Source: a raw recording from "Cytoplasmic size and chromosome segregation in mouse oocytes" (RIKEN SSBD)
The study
The authors artificially decrease or enlarge the cytoplasm of mouse oocytes, film them and controls through meiosis I, and ask whether cytoplasmic size affects the spindle and the chromosomes.

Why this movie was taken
It is one raw recording of many, collected to compare oocytes of different cytoplasmic size. Whether this oocyte was halved, doubled or a control was not recorded, nor was the stage at the first frame. It was not chosen for what it shows and may be uneventful. Left panel: confocal fluorescence, a maximum projection of 11 planes 4 µm apart, so depth is lost. Green (EGFP channel) is probably spindle microtubules and magenta (mCherry channel) probably chromosomes; both are inferred, as the archive names no markers. Right panel: transmitted light, middle plane only. Scale 0.119 µm per pixel at acquisition, field 53 µm. 161 frames about 5.17 min apart, 0 to 826.8 min; 42 are missing and black. Jumps of the whole field are probably the microscope re-centring. Images are smoothed, gamma 0.8, with fixed contrast per channel, so a weak channel can show mostly background; bleaching is uncorrected.

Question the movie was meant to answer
How do the green and magenta signals change in form, position and arrangement over the recording, and when?

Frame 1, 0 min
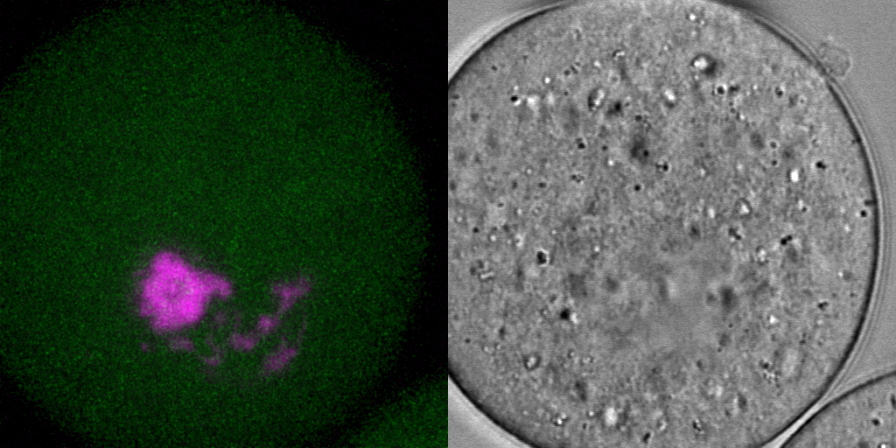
This is a mouse oocyte, a large cell whose chromosomes lie in a nucleus called the germinal vesicle until meiosis resumes. Normally the envelope then breaks down, chromosomes condense into paired bivalents, and microtubules organise around them from many acentriolar organising centres. The resulting spindle becomes bipolar, aligns the bivalents and, aided by actin, reaches the cortex, where homologues separate and one set leaves in a small polar body. The experiment asks whether cytoplasmic volume, which sets the supply and dilution of components, alters spindle assembly and chromosome behaviour.

This oocyte appears to be at, or close to, germinal vesicle breakdown. Its chromatin, the presumed mCherry signal, forms a compact mass about 9 µm wide with a dimmer core, probably chromatin packed around the nucleolus, while condensing strands spread some 20 µm across the former nuclear region. That region is a smooth, granule-poor patch in transmitted light without a clear envelope, so breakdown is likely but not proven. The presumed microtubule reporter is diffuse, with no spindle or asters; the projection could hide its exclusion from a nucleus.

The cell is only about 55–57 µm across, both in the sharply focused middle plane and in the deep projection, against the 70–80 µm usual for mouse oocytes (PMC4728387). That is roughly 40% of the volume of a 75 µm cell, so reduced cytoplasm is likely, although the treatment was not recorded.

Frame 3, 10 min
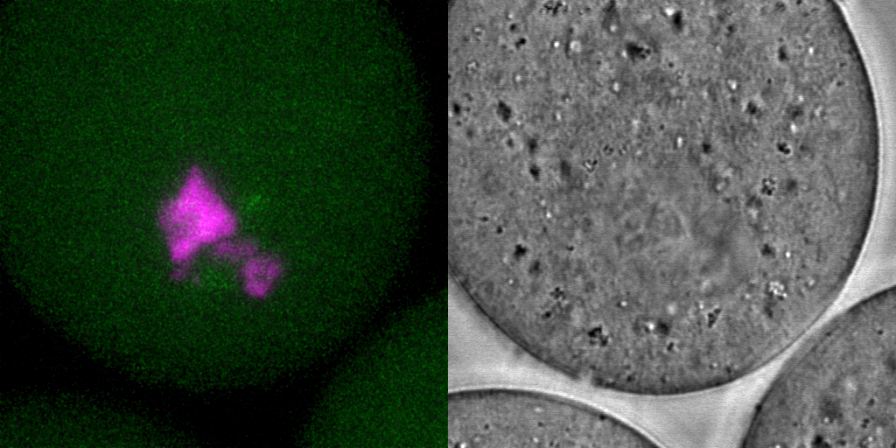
The oocyte is drawing its scattered chromatin together while the first local microtubule signal appears, which strengthens the case that the germinal vesicle has broken down. The outlying strands first become a short arc beside the main mass (5 min), then a small ring-like cluster about 5 µm across. The far end of the chromatin now lies roughly 10 µm from the main mass, down from about 15 µm.

The main mass has lost its dim core and become angular, which fits condensation of chromosomes around a dissolving nucleolus. Its pointed corners may be chromosomes under tension or simply overlapping in projection.

The presumed microtubule reporter now shows faint patches beside the chromatin in both later frames, probably early nucleation by organising centres or chromatin. There are no poles or spindle yet. Because the signal is so weak, gathering may depend partly on condensation, actin or collapse of envelope remnants; these frames cannot separate them. The former nuclear region remains granule-poor, so cytoplasmic mixing is incomplete.

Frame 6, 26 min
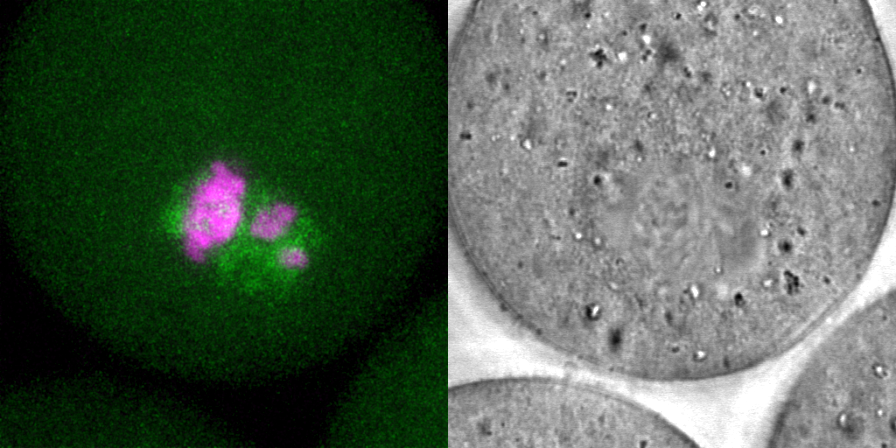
The oocyte has switched from sparse nucleation to vigorous microtubule assembly around its chromosomes. The presumed microtubule reporter, only faint patches at 10 min, now forms an uneven cloud about 19 µm across, flanking the main chromatin mass and embedding the outlying clusters. Such growth fits rising Cdk1 activity and nucleation by organising centres, helped by chromatin-driven Ran-GTP, though neither is visible here. The cloud has no clear axis or poles, so this is a disordered early array, not a bipolar spindle.

The chromosomes are more compact but not yet in one group. The ring-like cluster and its connecting strand have given way to two separate clumps, while the main mass has become denser and lumpy, probably through condensation. The farthest clump still lies about 11 µm from the main mass's centre, so gathering has not clearly advanced; reorganisation or rotation in projection could explain the new arrangement. The cloud roughly matches the still granule-poor former nuclear region, suggesting that assembly is confined there.

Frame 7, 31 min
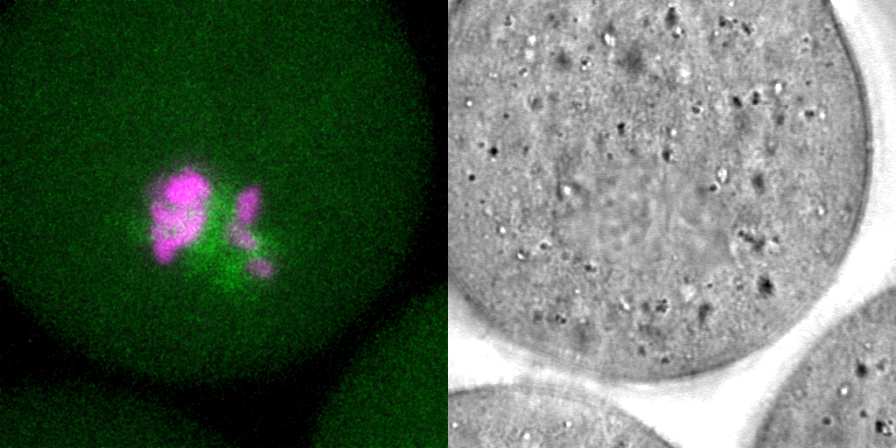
The oocyte is still reorganising its early microtubule array, and its chromosomes have not been drawn together. The presumed microtubule reporter has faded on the outer flank of the main chromatin mass and beyond the outlying clumps. It is now strongest across the main mass itself, in the gap between that mass and the clumps, and in the area just below the gap. In projection, the microtubules over the main mass may lie in front of it, behind it or among its chromosomes. Microtubules may be turning over quickly, with those close to and between chromatin groups favoured by overlapping Ran-GTP or by organising centres moving there. Rotation of the whole assembly in depth could give the same picture.

The nearer outlying clump now appears as two pieces, the lower one dimmer and overlapping microtubule signal. With the farthest clump they form a loose arc facing the main mass. These pieces are probably bivalents or small groups of them being separated and turned by microtubules, though rotation may simply have revealed a gap. The farthest clump remains about 11 µm from the main mass's centre, so the microtubules show no net inward pull yet, and no poles are visible.

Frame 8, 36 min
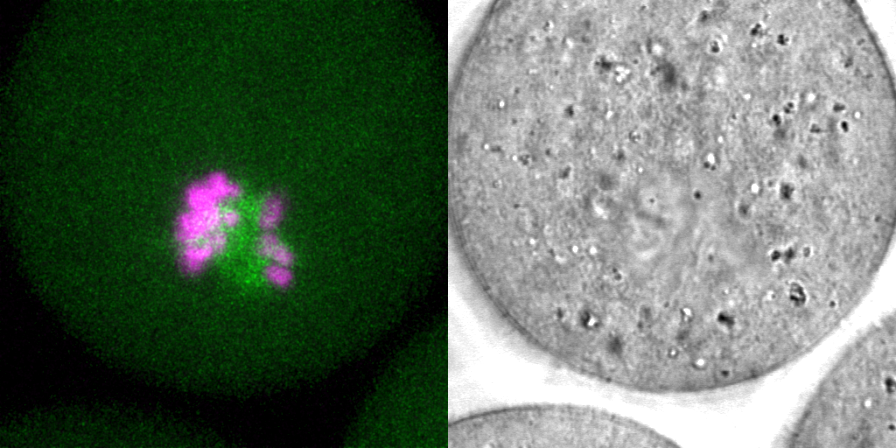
The oocyte is packing its microtubules into one core and resolving its chromosomes into discrete bodies around that core. The presumed microtubule reporter now forms a brighter, more compact patch about 12 µm across, which fills the gap between the chromatin groups and, in projection, also underlies or overlies the inner part of the main mass. The main chromatin mass has loosened into lobes, with small pieces projecting into the microtubules, and the outlying chromatin is now a row of three or four bodies along the opposite side. These are probably bivalents individualising through condensation and sideways contacts with microtubules, though rotation may also have separated overlapping ones.

In other mouse oocytes, chromosomes move to the outside of a microtubule ball before bipolarity; this arrangement resembles that stage, but projection cannot prove it. The groups remain about 11 µm apart, so they have still not been gathered, and no poles are visible. Faint streaks in the granule-poor region coincide with the array, possibly bundled microtubules excluding organelles.

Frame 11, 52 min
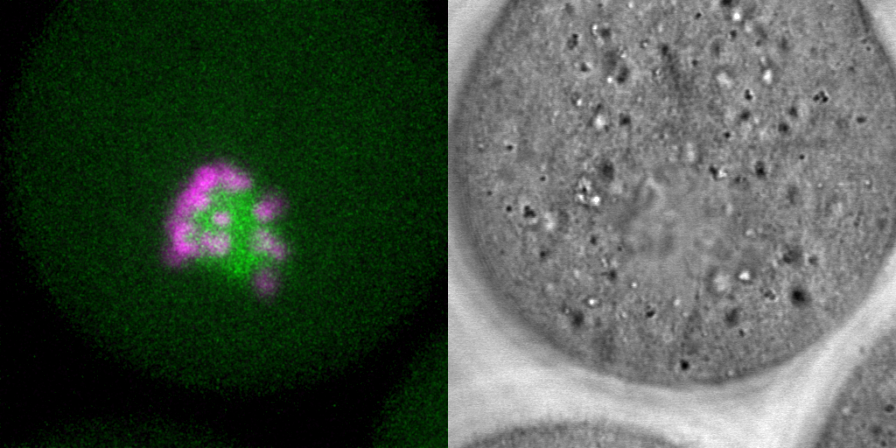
The oocyte is strengthening its central microtubule mass while its chromosomes spread around it. The presumed microtubule reporter brightens steadily through 41 min and now fills a dense core about 10 µm long. Bleaching would dim it, so this probably reflects continued nucleation and bundling. The main chromatin mass has thinned and opened into a curved band hugging one side of the core, while three outlying groups, the middle one apparently double, remain on the other.

This strengthens the reading of a microtubule ball with chromosomes at its surface. In other mouse oocytes, chromosome-arm motors and sideways microtubule contacts help push bivalents outward; a similar process is plausible here. Two small chromatin bodies overlie the core, but in projection they may lie above or below it.

The farthest group is still about 11–12 µm from the main mass's centre, so the chromosomes are being redistributed rather than gathered. The core still shows no clear poles or spindle axis.

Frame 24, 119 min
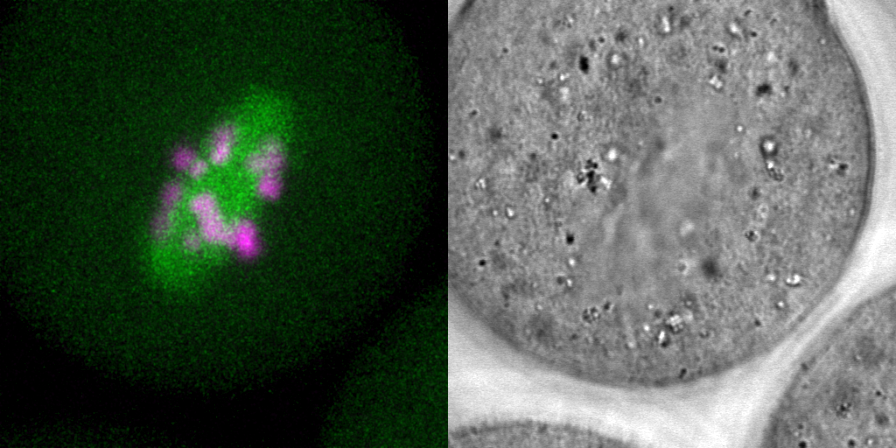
The oocyte has turned its microtubule ball into an elongated, probably bipolar spindle. At 62 min the array was still compact and edged by chromosomes. By 78–83 min its bright core measures about 17 by 12 µm, so an axis is already emerging, and the chromatin band has broken into separate bodies, probably individual bivalents or small groups. The axis then keeps its direction while the core lengthens to about 20 µm by 98 min and 25 µm by 119 min without becoming wider. Rotation into the image plane could exaggerate this growth.

In other mouse oocytes, kinesin-5 pushes antiparallel microtubules apart while organising centres sort to opposite ends; that probably drives elongation here. The ends remain broad, consistent with acentriolar poles.

Chromosomes near the ends at 98 min now mostly occupy the middle 14–15 µm, leaving microtubule-rich ends largely free of chromatin. Growth of the ends and chromosome congression could both contribute. They form a loose belt, not a tight metaphase plate. The granule-poor zone has elongated along the same axis, supporting organelle exclusion, and the spindle has not clearly moved to the cortex.

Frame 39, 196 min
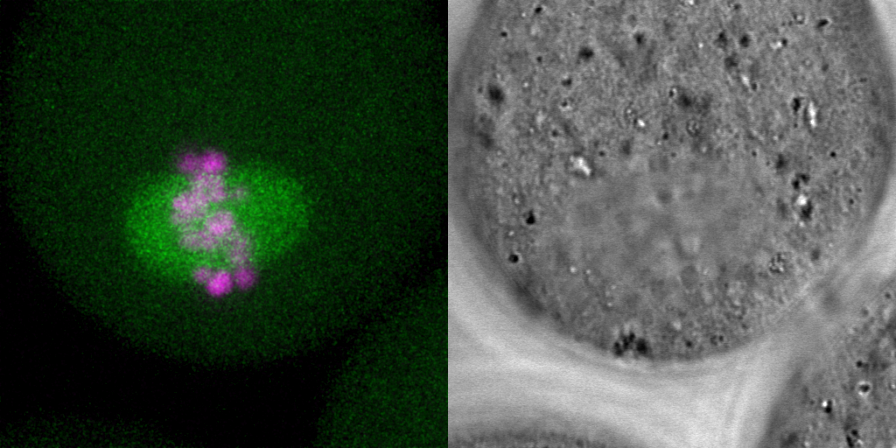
The oocyte is moving its chromosomes toward the spindle equator, so prometaphase is advancing without segregation. The gathering is not smooth. The bodies' spread along the spindle narrows from about 14 µm at 140 min to 9 µm at 165 min, reopens to 14 µm at 176–181 min, then closes by 196 min into a band about 8–10 µm thick across the axis. Such reversals fit bivalents whose attachments are still being made and lost, though tilt could contribute. In other mouse oocytes, chromosome-arm motors and kinetochore attachments drive this congression. Bodies protruding beyond both sides of the microtubules suggest an equatorial belt, not yet a tight metaphase plate.

The presumed microtubule reporter shows a plump, broad-ended barrel whose bright core shortens gradually, from about 25 µm at 119 min to 21 µm at 196 min. The axis swings roughly 30° from 140 min, about half of it after 186 min, while granules stay nearly in place. The spindle therefore turned within the cell, and tilt in depth may explain part of the shortening and of the tighter band.

The spindle's centre also nears the closest sideways cortex, from about 22 to 16–17 µm, mostly by 186 min. This may be early actin-aided migration, though changing focus or cell rolling could contribute.

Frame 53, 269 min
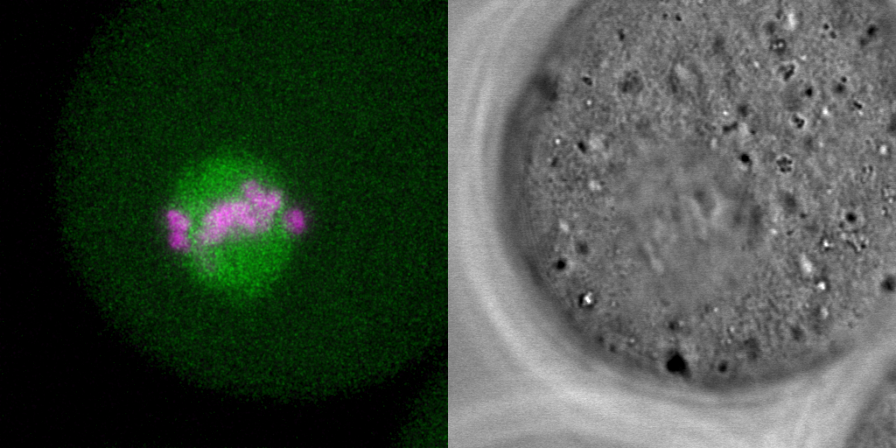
The oocyte is aligning its bivalents into a narrower plate, reaching a late prometaphase or metaphase-like state without segregation. The main chromatin band thins from about 9 µm at 196 min to 4–5 µm by 258 min and remains about 5 µm at 269 min. Chromosomes still project beyond both sides of the spindle, and a faint body lies off the plate toward one pole. Fine streaks parallel to the spindle axis, seen near the plate in transmitted light at 258 min, could be bivalents under opposing pull, suggesting bi-orientation without proving it.

The spindle swings through most of a right angle, fastest between 222 and 243 min. A dark granule cluster stays near the same cortex, so the spindle turned within the cell. Its length falls from about 21 to 17 µm; tilt should broaden an aligned plate, so the narrow band favours some real shortening or compaction.

The spindle centre now lies about 19 µm from the nearest sideways cortex, back from 16–17 µm, so the suggested sideways migration has not continued. However, the bivalents are in focus at 258 min in a plane where the cell outline has become blurred. The spindle therefore probably sits above or below the cell's equator, and migration in depth remains possible.

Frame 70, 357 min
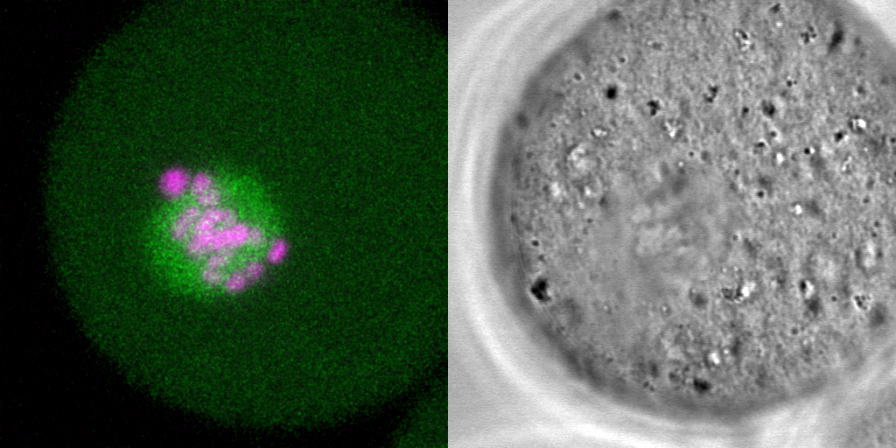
The oocyte is keeping its bivalents in a belt around the spindle equator, with no segregation, while that belt turns relative to our view. Edge-on at 284 min, the chromatin is still a narrow band across a spindle about 16 µm long, which supports the earlier reading of real compaction. By 310 min the bivalents spread into a rosette over a nearly round microtubule array, then by 341–357 min form an oblique, broader belt. The outermost bodies stay about 14–15 µm apart throughout, so tilting in depth explains this better than lost alignment, though some loosening is possible.

Elongated bivalents now lie across the belt, roughly parallel to the inferred spindle axis. This fits homologues pulled toward opposite poles while still joined.

The cytoplasmic granules rearrange after 310 min, so the whole cell may have rolled. A granule-poor zone reaches toward the nearest cortex at 357 min. The spindle centre remains about 19 µm from that cortex sideways, but the cell outline is blurred in the plane of the spindle, so the spindle may be closer to the cortex above or below.

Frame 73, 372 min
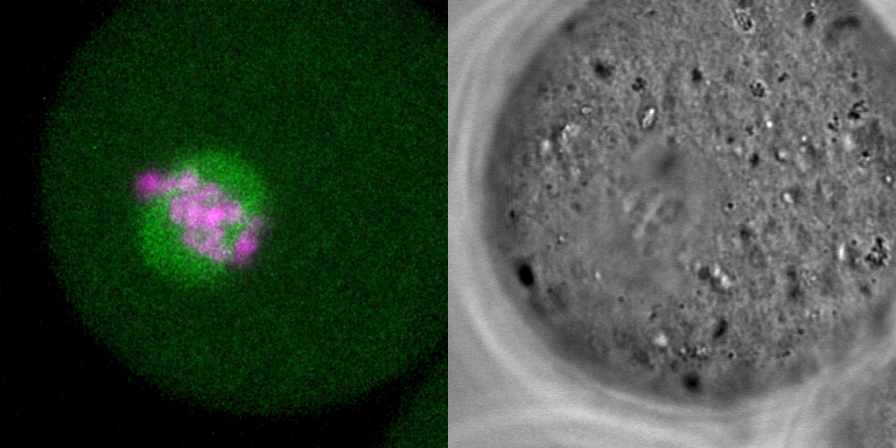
The oocyte is holding its bivalents at the spindle equator without separating them, while the spindle probably rocks relative to our view. From 357 to 367 min the elongated bivalents give way to rounder bodies spread across a wider, rosette-like belt. By 372 min they overlap again in an oblique band about 7 µm thick, with the microtubule reporter on both sides. Bivalents stretched between poles would look round when seen nearly end-on, so tilting explains this quick reversal better than lost and regained alignment, though small oscillations along the spindle could add to it.

The outermost bodies remain about 13–15 µm apart. One stays at the belt's rim, outside most of the microtubule signal, but near the equatorial plane rather than at a pole.

In transmitted light, streaks parallel to the inferred spindle axis persist, consistent with homologues under opposing pull. The spindle and a cortical granule shift together, so this is whole-cell displacement. No sideways approach to the cortex is evident, and the projection hides any approach in depth.

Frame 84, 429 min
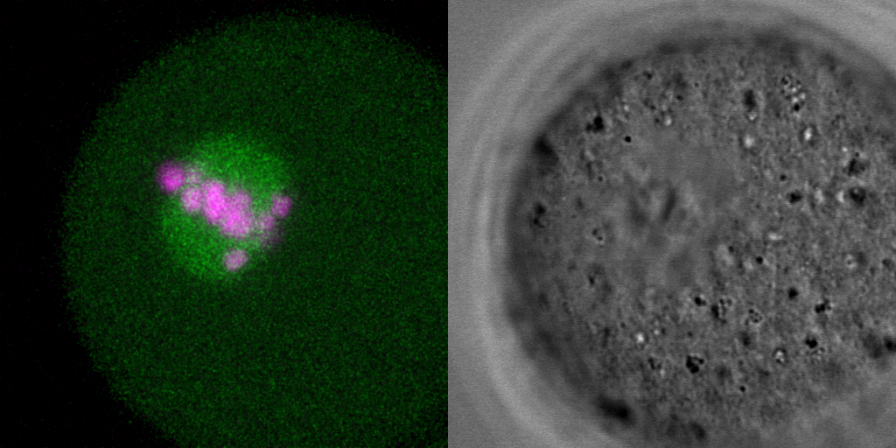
The oocyte is holding most bivalents at the spindle equator, but at least one body now looks misaligned, so the chromosomes are not segregating as two sets. From 372 to 393 min the belt remains loose. By 419 min its central part has narrowed to about 5 µm, while its far end has opened into two bodies on opposite sides of the equator. The clearer one lies 5–6 µm off the equatorial line at 419 min, closes to under 4 µm at 424 min, and is 5–6 µm off again at 429 min.

Tilt can widen a belt, but it does not easily explain outliers beside a narrow band. That makes real misalignment more likely and weakens the earlier preference for tilt alone. The back-and-forth suggests a bivalent with unstable or one-sided attachment, though a prematurely separated homologue is possible; its copy number is unresolved.

The spindle remains plump, about 16–17 µm long, and anaphase is not evident. Its centre stays 18–20 µm from the nearest sideways cortex, while the cell outline remains blurred in its plane, so it may be nearer to the cortex in depth.

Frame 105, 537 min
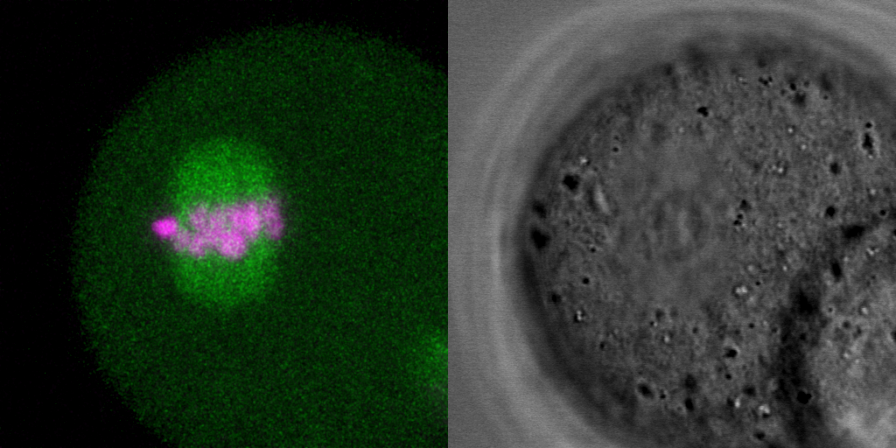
The oocyte has brought the clearest misaligned body back to the spindle equator. It lay 5–6 µm off the plate at 429 min, nears it by 444 min and is no longer distinct beside the band at 465 min. This fits delayed congression, probably through corrected or newly formed kinetochore attachments, though rotation could help hide it.

Another chromatin body stays at the belt's rim, outside most of the microtubule signal. It sits about 3 µm toward one pole from 506 to 517 min and returns near the equatorial line by 537–543 min, so its attachment may be unstable, or tilt may have shifted it.

The spindle lengthens from about 16–17 to 19 µm by 501 min and remains so, through growth or a more side-on view. The chromatin widens again slightly, with loop-like outlines along the axis suggesting stretched bivalents. It remains one band, so anaphase is not evident. The spindle centre stays about 17–19 µm from the nearest sideways cortex. The bivalents are in focus where the cell outline is blurred, so the spindle is displaced from the cell's equator in depth and may already be near the cortex there.

By 517 min a second, granule-poor cell overlaps this one, carrying its own microtubule and chromatin signal; it may be a neighbour's polar body, or a neighbouring oocyte.

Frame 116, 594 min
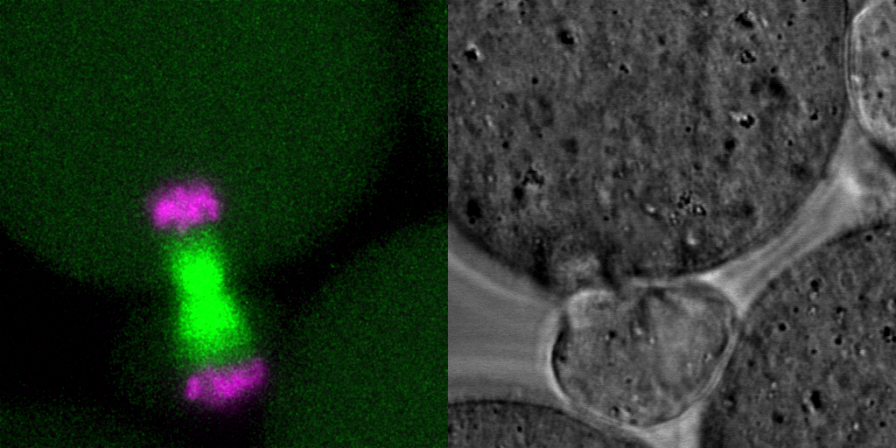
The oocyte has entered anaphase I and is extruding its polar body. The rim body merges into the chromatin belt by 574 min, when the belt is still undivided. By 584 min two chromatin sets lie about 16 µm apart, so homologues separated quickly. This fits APC/C-driven separase activation, which is not visible here. The sets look similar in size and no laggard is apparent, though copy number is unresolved.

By 594 min the sets are about 21 µm apart, one in the oocyte and one in a cell-like body roughly 21 by 16 µm. The microtubule reporter is concentrated between them, with a waist about 5–6 µm wide at the oocyte–polar body boundary. A contractile actomyosin ring is probably squeezing the central spindle there; complete separation is not shown.

Lobed membrane overlies the outer set at 584 min, within the oocyte's blurred outline. By 594 min the outline is sharp and the polar body lies at its edge. The spindle therefore probably met the cortex above or below the cell's equator, and the cell then rolled. Late movement may also have helped: in other mouse oocytes, Cdk1 inactivation at anaphase onset triggers actin that drives the spindle into the cortex and makes it protrude, which can make up for absent earlier migration (PMC6168559).

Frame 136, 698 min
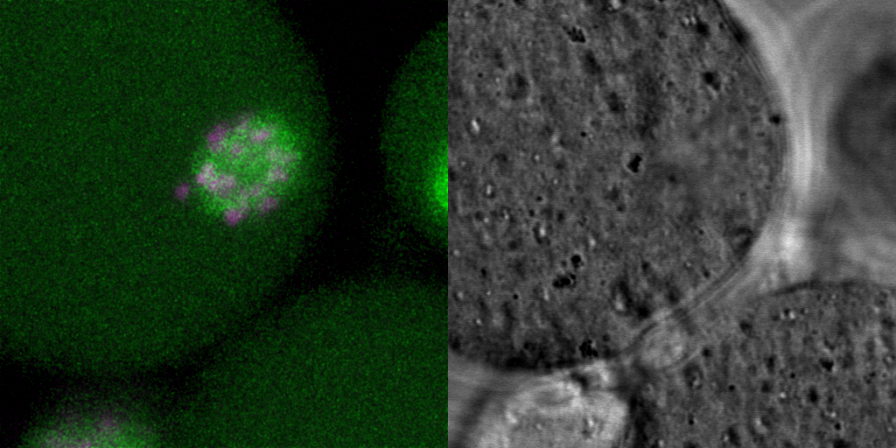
The oocyte has finished dividing its meiosis I spindle and gone straight on to build a new array, probably the start of meiosis II. The waist in the central microtubules tightens from about 6 µm at 594 min to 3 µm at 646 min, and by 661 min the reporter is interrupted at the oocyte–polar body boundary. This fits ring constriction with midzone disassembly, although a thin membrane bridge could persist.

The retained chromosomes stay in a compact mass until 646 min, then separate into discrete bodies from 661 min as microtubules gather among them. They form no interphase-like nucleus, consistent with Cdk1 activity rising again without DNA replication. The array is clearly elongated at 682 min, about 18 by 10 µm, so it may already be bipolar; in other mouse oocytes a bipolar-shaped spindle reforms soon after entry into meiosis II (PMC7253481). By 698 min it has become plumper, about 15 by 11 µm, through reshaping or tilt. Its chromosomes are scattered, one just outside, so they are unaligned or the array is seen obliquely.

The array lies about 10 µm from the nearest sideways cortex, while its sideways distance from the polar body grows from roughly 20 to 36 µm; spindle movement, cell rolling or polar-body displacement could explain this. The polar body keeps its chromatin and weaker microtubules.

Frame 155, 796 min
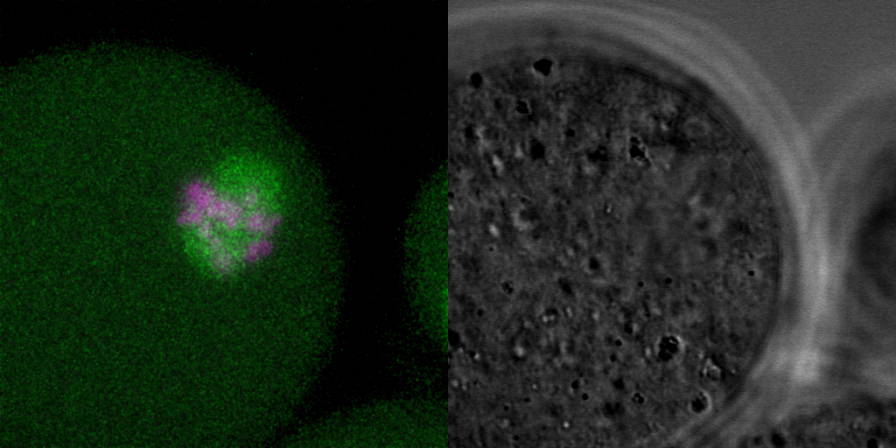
The oocyte is arranging its retained chromosomes across a new spindle, probably in meiosis II prometaphase, with no second segregation. From 729 to 765 min, more than a dozen chromatin bodies remain scattered over and around a plump, slightly elongated microtubule array about 15 by 11–12 µm. By 796 min most lie in an oblique belt about 13 µm long and 5–6 µm thick. The presumed microtubule reporter extends beyond both sides of the belt, giving a broad-ended array about 15–17 µm long. Some fainter chromatin remains on one side, so alignment is incomplete.

Motors on chromosome arms and kinetochore–microtubule attachments probably help gather these chromosomes. However, an equatorial disc first seen obliquely and then turned side-on would look much the same. The array never became fully round, so bipolarity and some congression may have begun before they became visible. The array stays about 11–12 µm from the nearest cortex, with no clear sideways approach. The polar body is now outside the field, so its fate cannot be followed.

